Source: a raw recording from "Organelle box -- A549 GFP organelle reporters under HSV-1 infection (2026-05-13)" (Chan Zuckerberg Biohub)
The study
Live A549 human lung adenocarcinoma cells, each well carrying one GFP-tagged organelle marker, are filmed uninfected or infected with mCherry-tagged herpes simplex virus 1 (HSV-1) at MOI 3. The collection allows organelles to be compared with and without infection.

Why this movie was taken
It is one of 9 uninfected control fields from well D4; 16 infected fields with the same marker come from well C4. Top left: GFP-tagged EEA1, marking early endosomes. Top right: label-free phase computed from brightfield, one plane. Bottom left: the virus's mCherry channel, one plane; no virus was added to this well. Bottom right: Hoechst (DNA), one plane. There are 8 frames, 3 h apart, from 0 to 21 h after virus was added to the infected wells; 0.352 µm per pixel. Spinning-disk confocal. GFP is a maximum projection that may not span the cells' whole depth, so height is lost. Fluorescence is shown reduced in size, with gamma 0.7 and fixed contrast; the brightest parts can saturate. Bleaching, drift and focus are uncorrected. Cells can move, divide or detach unseen between frames. Fields of one well may overlap and are not independent replicates. The field was not chosen for what it shows.

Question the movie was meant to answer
Without virus, do the EEA1 signal, the cells and their nuclei change over 21 h, and if so how?

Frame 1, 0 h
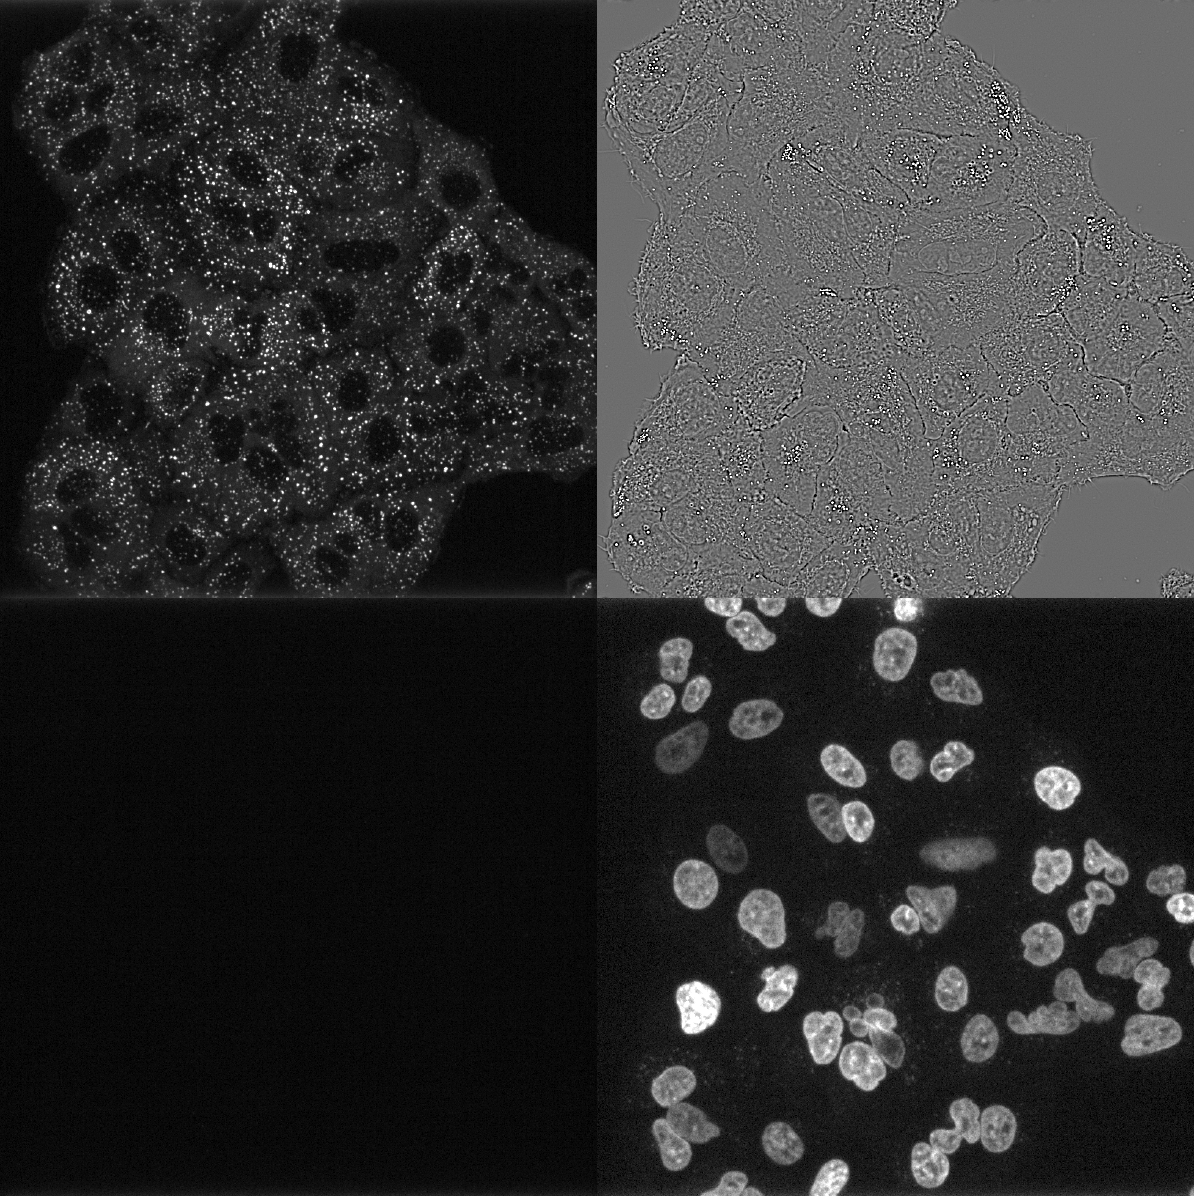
These A549 cells form a flat epithelial island, joined along thin phase-visible borders and with free edges facing bare substrate. Each cell continually internalises membrane and receptors into early endosomes, where cargo is sorted for recycling or degradation. EEA1 is recruited from the cytosol by Rab5-GTP and the lipid PI3P, and it tethers incoming vesicles so that they can fuse. GFP-EEA1 therefore reports both endosome-bound protein and a soluble pool. This uninfected well tests how far endosomes, cells and nuclei change on their own over 21 h, the baseline for judging HSV-1 effects.

At the start the endosomal system looks well populated: hundreds of discrete EEA1 puncta fill the cytoplasm over a weak diffuse pool that is largely absent from nuclei. Some cells hold denser, brighter puncta, probably reflecting differences in expression or endosome load, though the projection cannot separate overlapping endosomes. The mCherry channel is blank, as expected without virus.

The nuclei are strikingly varied. Many are smooth ovals, but others are lobed or constricted, and one cluster includes small round bodies resembling micronuclei. Past mitotic errors in this aneuploid line could explain these shapes, which were present before filming began. Hoechst brightness also varies, through DNA content, dye uptake or nuclear height relative to the single plane. No clear metaphase or anaphase figure is visible.

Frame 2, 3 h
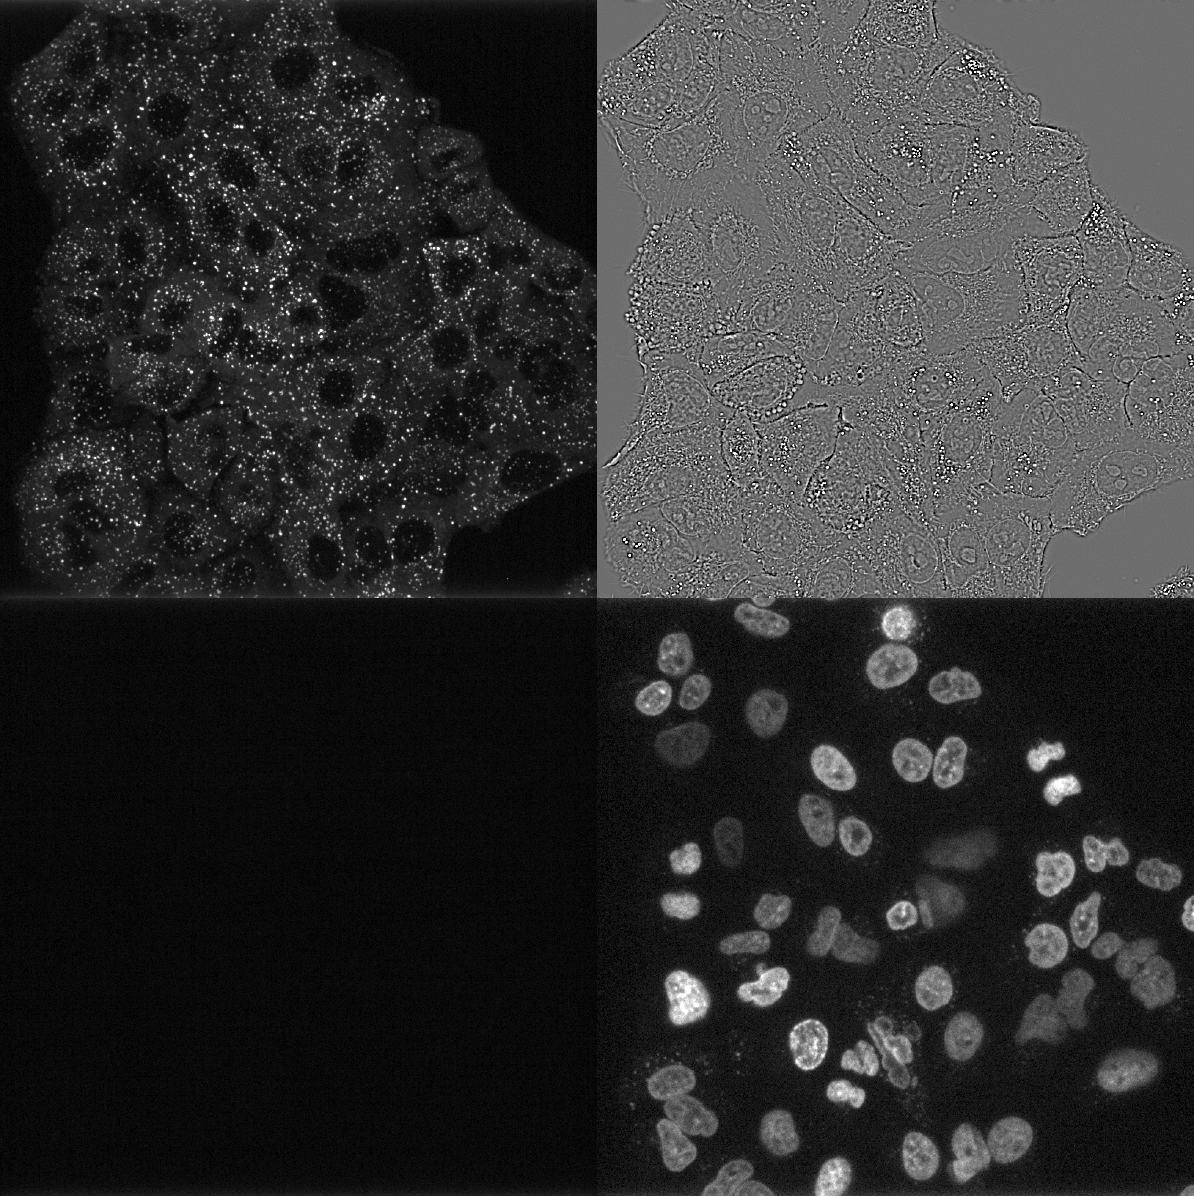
The cells keep cycling without virus: several appear to have divided within these 3 h, with mitosis falling between frames. At the right free edge, one large nucleus is replaced by two small, bright, crumpled nuclei in two adjoining compact cells. Near the left edge, a large round nucleus gives way to a similar pair, and its neighbour to a dimmer pair. A fourth pair has probably formed in the lower-middle cluster, though crowding makes that lineage uncertain. The small, bright nuclei suggest recent mitotic exit, with chromatin still decondensing and nuclei yet to expand.

Early endosomes persist through this turnover. EEA1 puncta still fill most cells, and the left-edge daughters hold them about as densely as their presumed mother did, so both received or rebuilt endosomes. The right-edge daughters also contain many puncta, but small, dim ones, many gathered beside the nuclei. Their presumed mother already had few bright puncta at 0 h, so this faintness may be a trait of that cell (lower expression or smaller endosomes) and need not reflect division.

The abnormal nuclear cluster has been rearranged, with part now elongated, so its shapes are not fixed. The mCherry channel remains blank.

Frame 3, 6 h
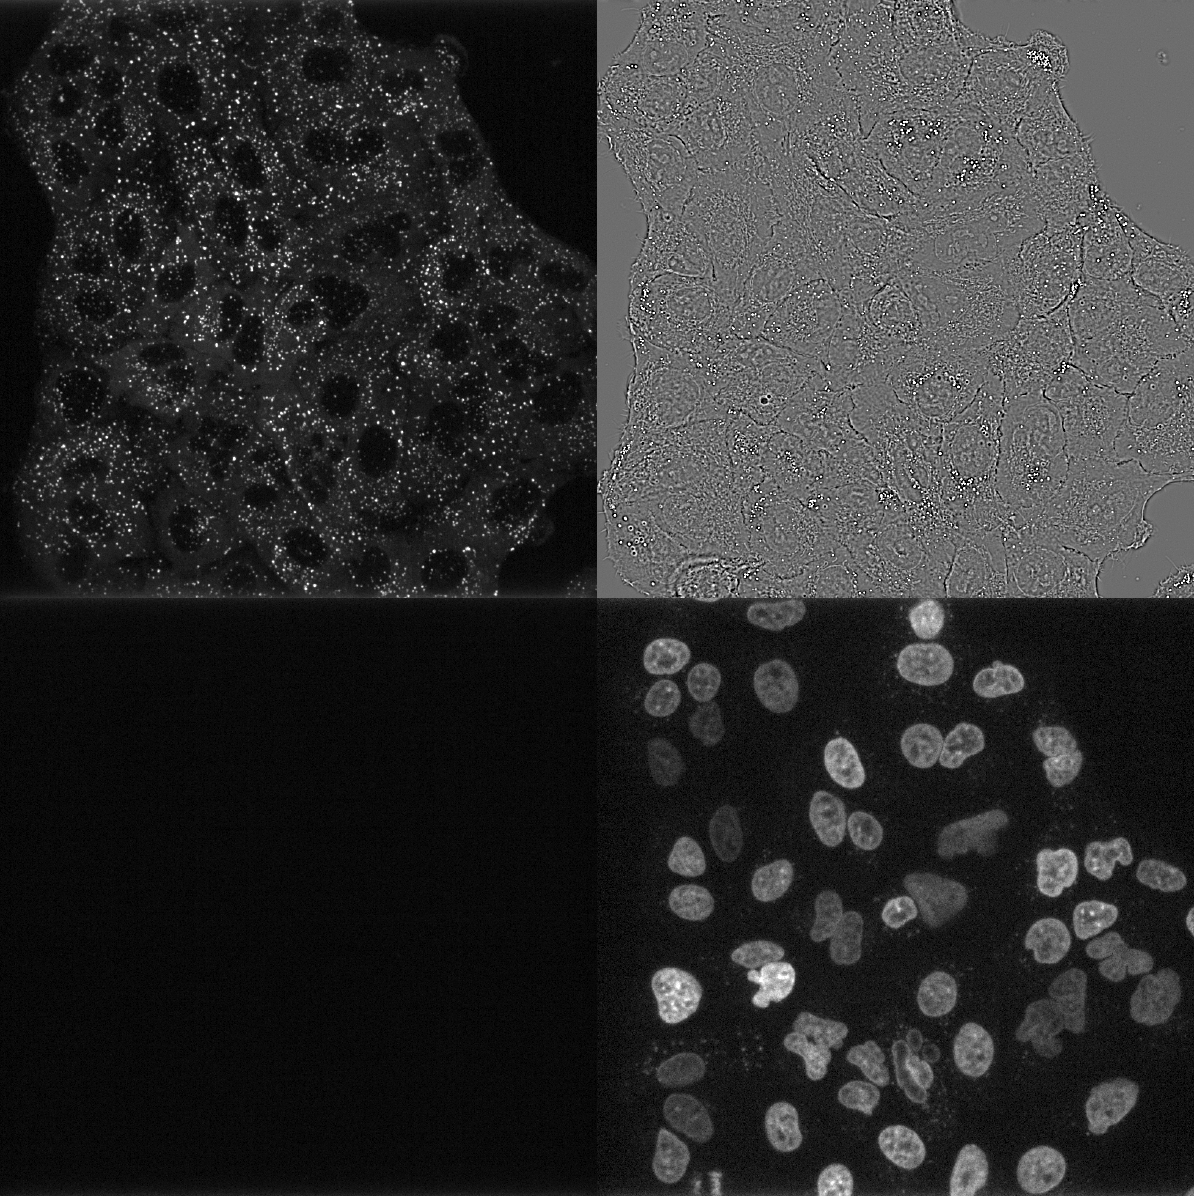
The newly divided cells are returning to interphase. The right-edge and left-edge nuclear pairs have become larger, smoother and dimmer, as expected when chromatin decondenses and nuclear import re-expands the nucleus, which supports the earlier reading of recent mitotic exit. The right-edge nuclei lost more than half their Hoechst brightness, more than non-dividing nuclei did. These daughters have also flattened, but their nuclei now touch. They may simply have moved together, or cytokinesis may have failed; the border between them is not clear enough to tell.

Cycling continues. In the lower middle, two irregular, dimmer nuclei replace one bright, speckled nucleus, probably through another division between frames. At upper left, one of two conspicuously Hoechst-dim nuclei has given way to two smaller nuclei that are just as dim, so this low staining probably passed to both daughters. At the lower field edge, two parallel chromatin bars lie inside a rounded cell: an anaphase, the first mitosis caught directly.

Early endosomes remain abundant, with discrete EEA1 puncta still filling most cytoplasm. Individual endosomes cannot be followed across 3 h, but their steady distribution suggests that Rab5/PI3P-dependent recruitment continues. The abnormal nuclear cluster keeps its small round bodies, and mCherry stays blank.

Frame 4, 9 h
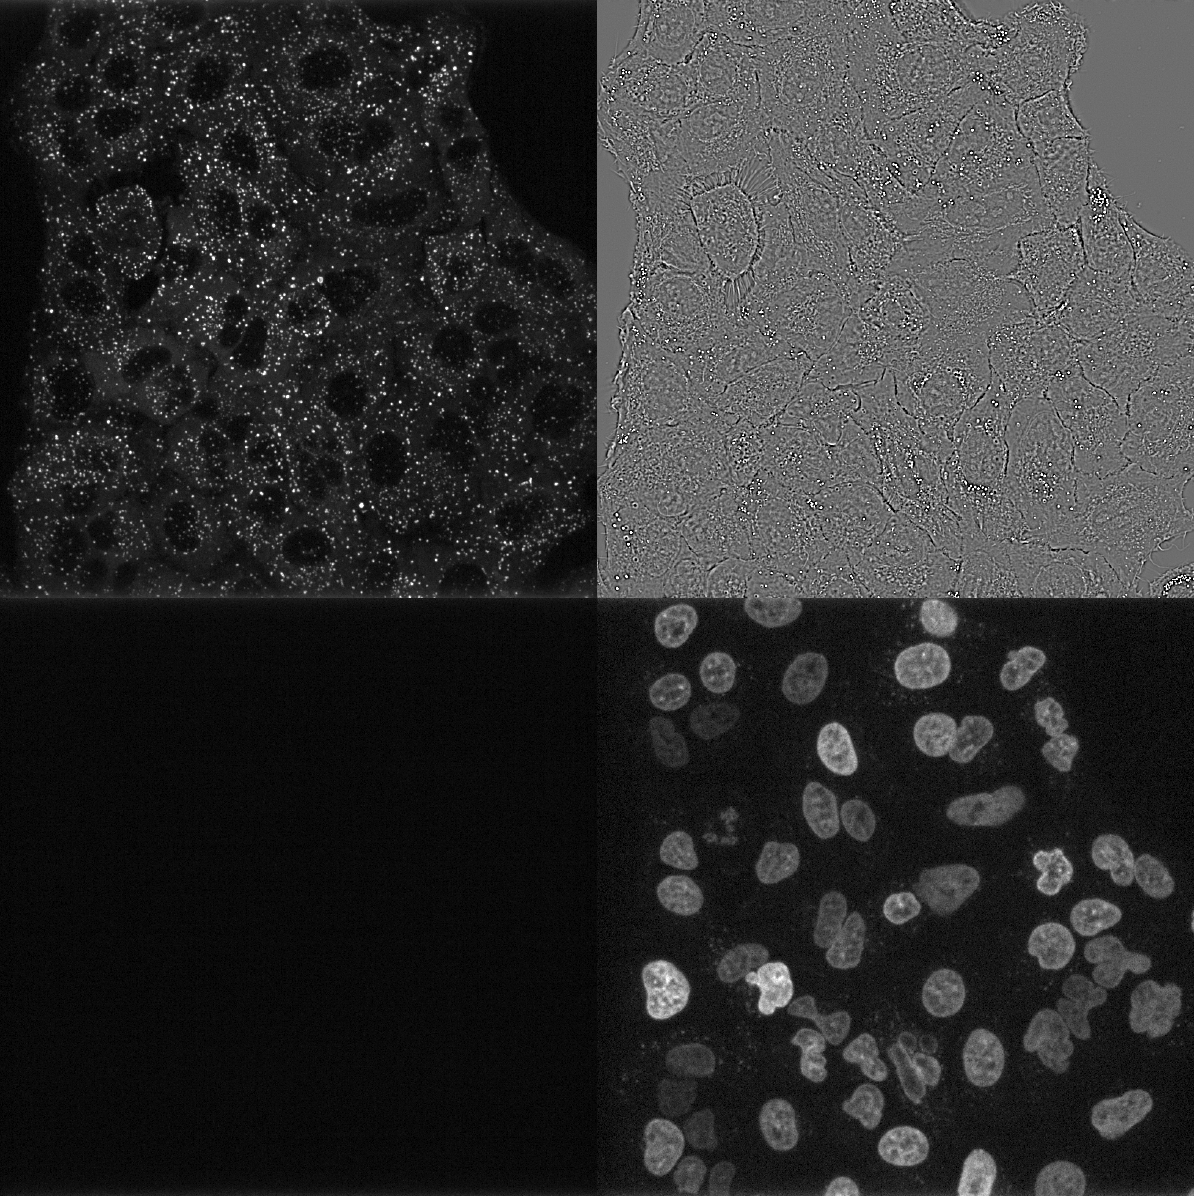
A cell near the left edge has entered mitosis. Its dim oval nucleus has given way to separate chromatin clumps, and the cell has drawn in, leaving radiating retraction fibres that still tether it to the substrate. The clumps form no clear plate, so it is probably in prometaphase, although one Hoechst plane cannot exclude misaligned chromosomes or a multipolar spindle. EEA1 puncta persist and the cell's large nuclear void has gone, so early endosomes remain, now sharing space once held by the nucleus.

The lower-edge anaphase has probably produced the two small nuclei now nearby. Just above them, two smaller dim nuclei replace one, suggesting another division. The right-edge daughters' nuclei have moved apart, with a phase border apparently between them, favouring completed cytokinesis over failure.

In the lower-middle cluster one nucleus is now dumbbell-shaped, so interphase nuclei continue to deform. At the upper-right free edge, a compact protrusion has spread into a broad margin. Elsewhere EEA1 puncta stay abundant; mCherry is still blank.

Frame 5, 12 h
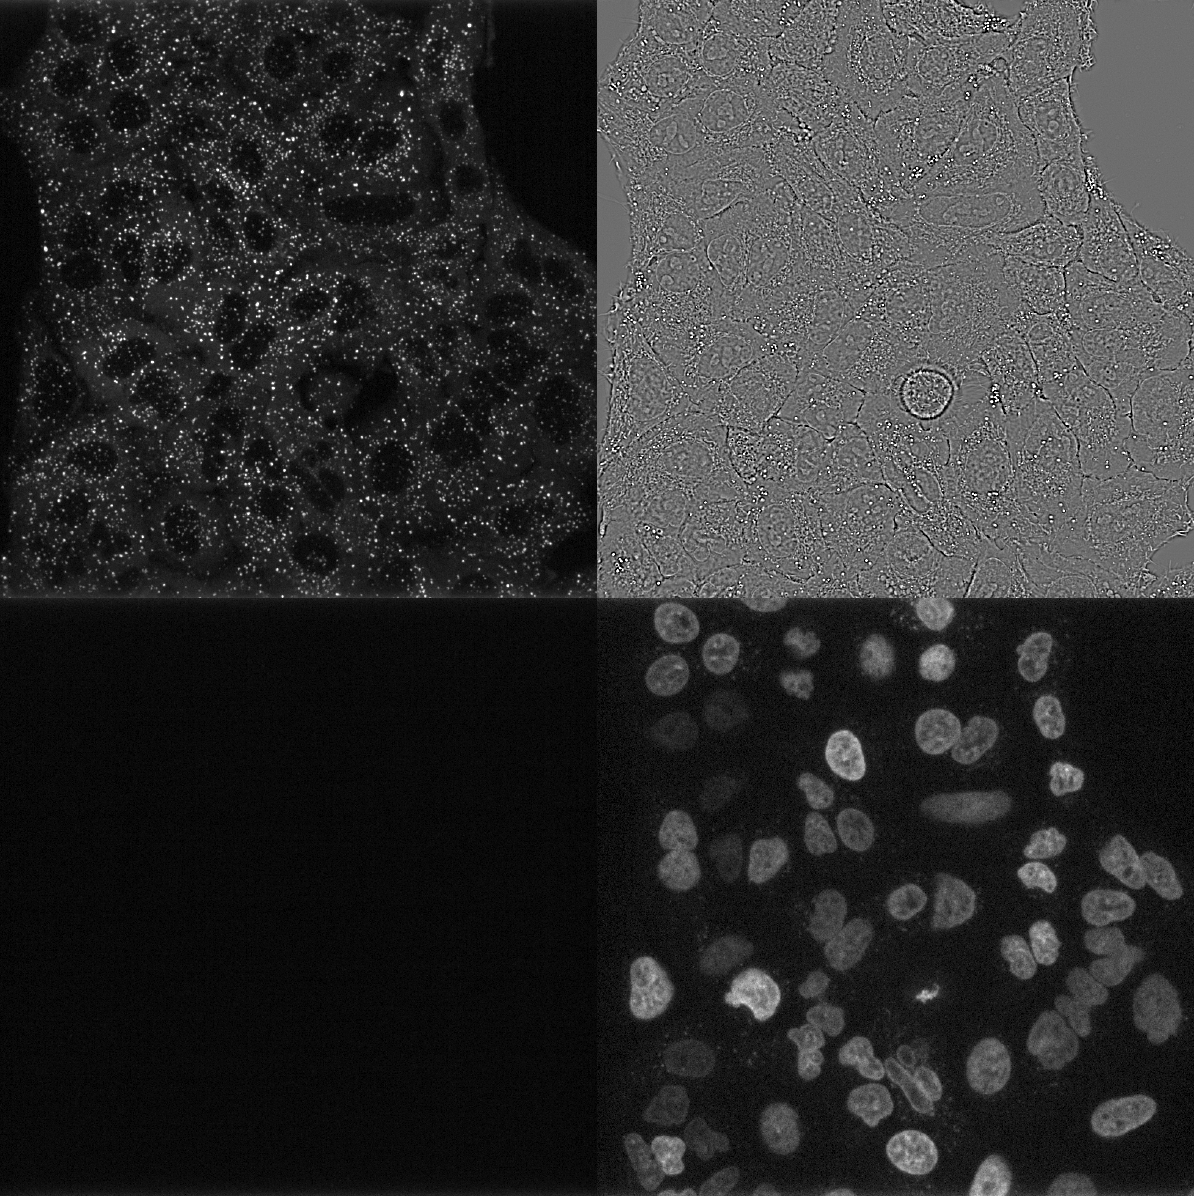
Division has become frequent, so the uninfected cells are still proliferating at 12 h. The left-edge prometaphase cell has re-spread and lost its retraction fibres. Two equally dim nuclei now occupy its place, favouring a completed bipolar mitosis. Small nuclear pairs probably replace single nuclei at five other sites: two near the top, two toward the right edge and one in the upper middle, where one of two adjoining nuclei has become two. All these divisions fell between frames. Near the centre, another cell has rounded up around compact, bright chromatin, probably a metaphase plate seen edge-on.

That mitotic cell keeps discrete EEA1 puncta, but fewer per area than most interphase regions, unlike the earlier prometaphase cell. Its diffuse signal is no brighter than in its neighbours, so the frame gives no sign that EEA1 has been released into the cytosol in bulk. Early endosomes may be reorganised, but rounding could also lift them outside the projected depth. Interphase cells keep abundant puncta.

The dumbbell nucleus now appears as two bodies: its neck may have severed, or a thin bridge may lie out of plane. mCherry stays blank.

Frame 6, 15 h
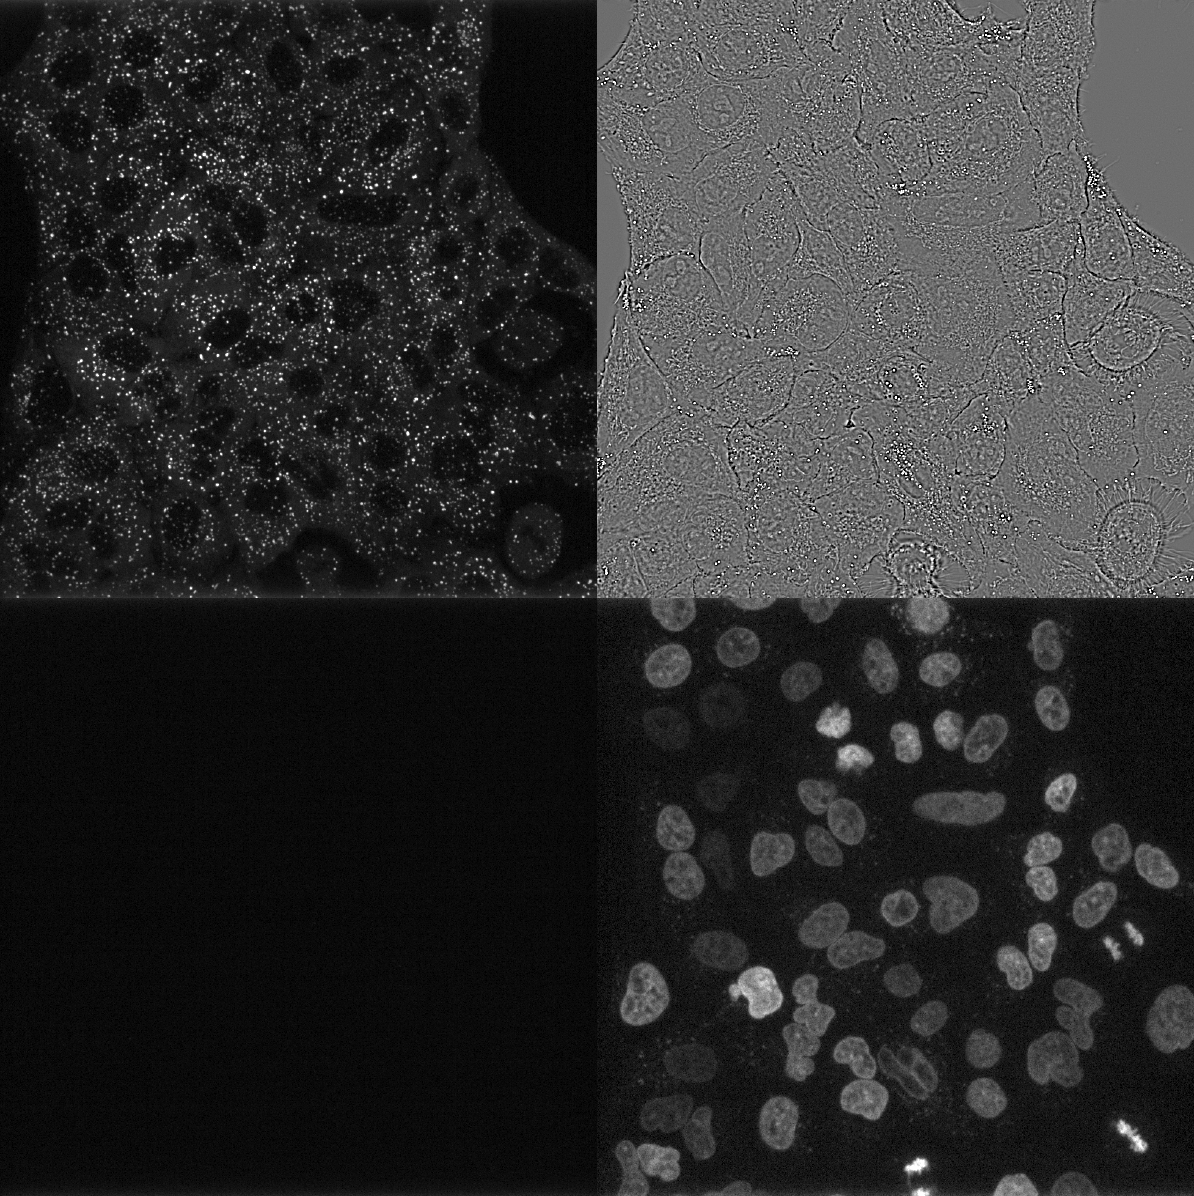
Proliferation is continuing at 15 h, with three mitoses caught at once. A cell near the right edge is in anaphase, with two parallel chromatin bars. A rounded cell at lower right has a compact plate, so it is in metaphase, with retraction fibres still anchoring it. At the bottom edge, a cell with two dense chromatin masses is probably in anaphase or telophase. The central metaphase cell from 12 h has re-spread, and two small, dim nuclei lie there, consistent with completed division. Three other nuclei have probably divided unseen, including the bright oval in the upper middle, now two crumpled bright nuclei.

All three mitotic cells retain EEA1 puncta, but these are somewhat sparser and clearly dimmer than in interphase cells, strengthening the link with mitosis. The diffuse pool has not risen to match, so smaller endosomes or less EEA1 on each fit as well as release, and rounding may still lift endosomes outside the projection. Around the central daughters, bright puncta are abundant, suggesting rapid recovery.

The bright, notched nucleus keeps the small bleb it has carried since the start, so this outpouching is a stable feature, perhaps reflecting local lamina weakness. The abnormal cluster is fading in Hoechst relative to its neighbour, and its round bodies are no longer distinct. mCherry stays blank.

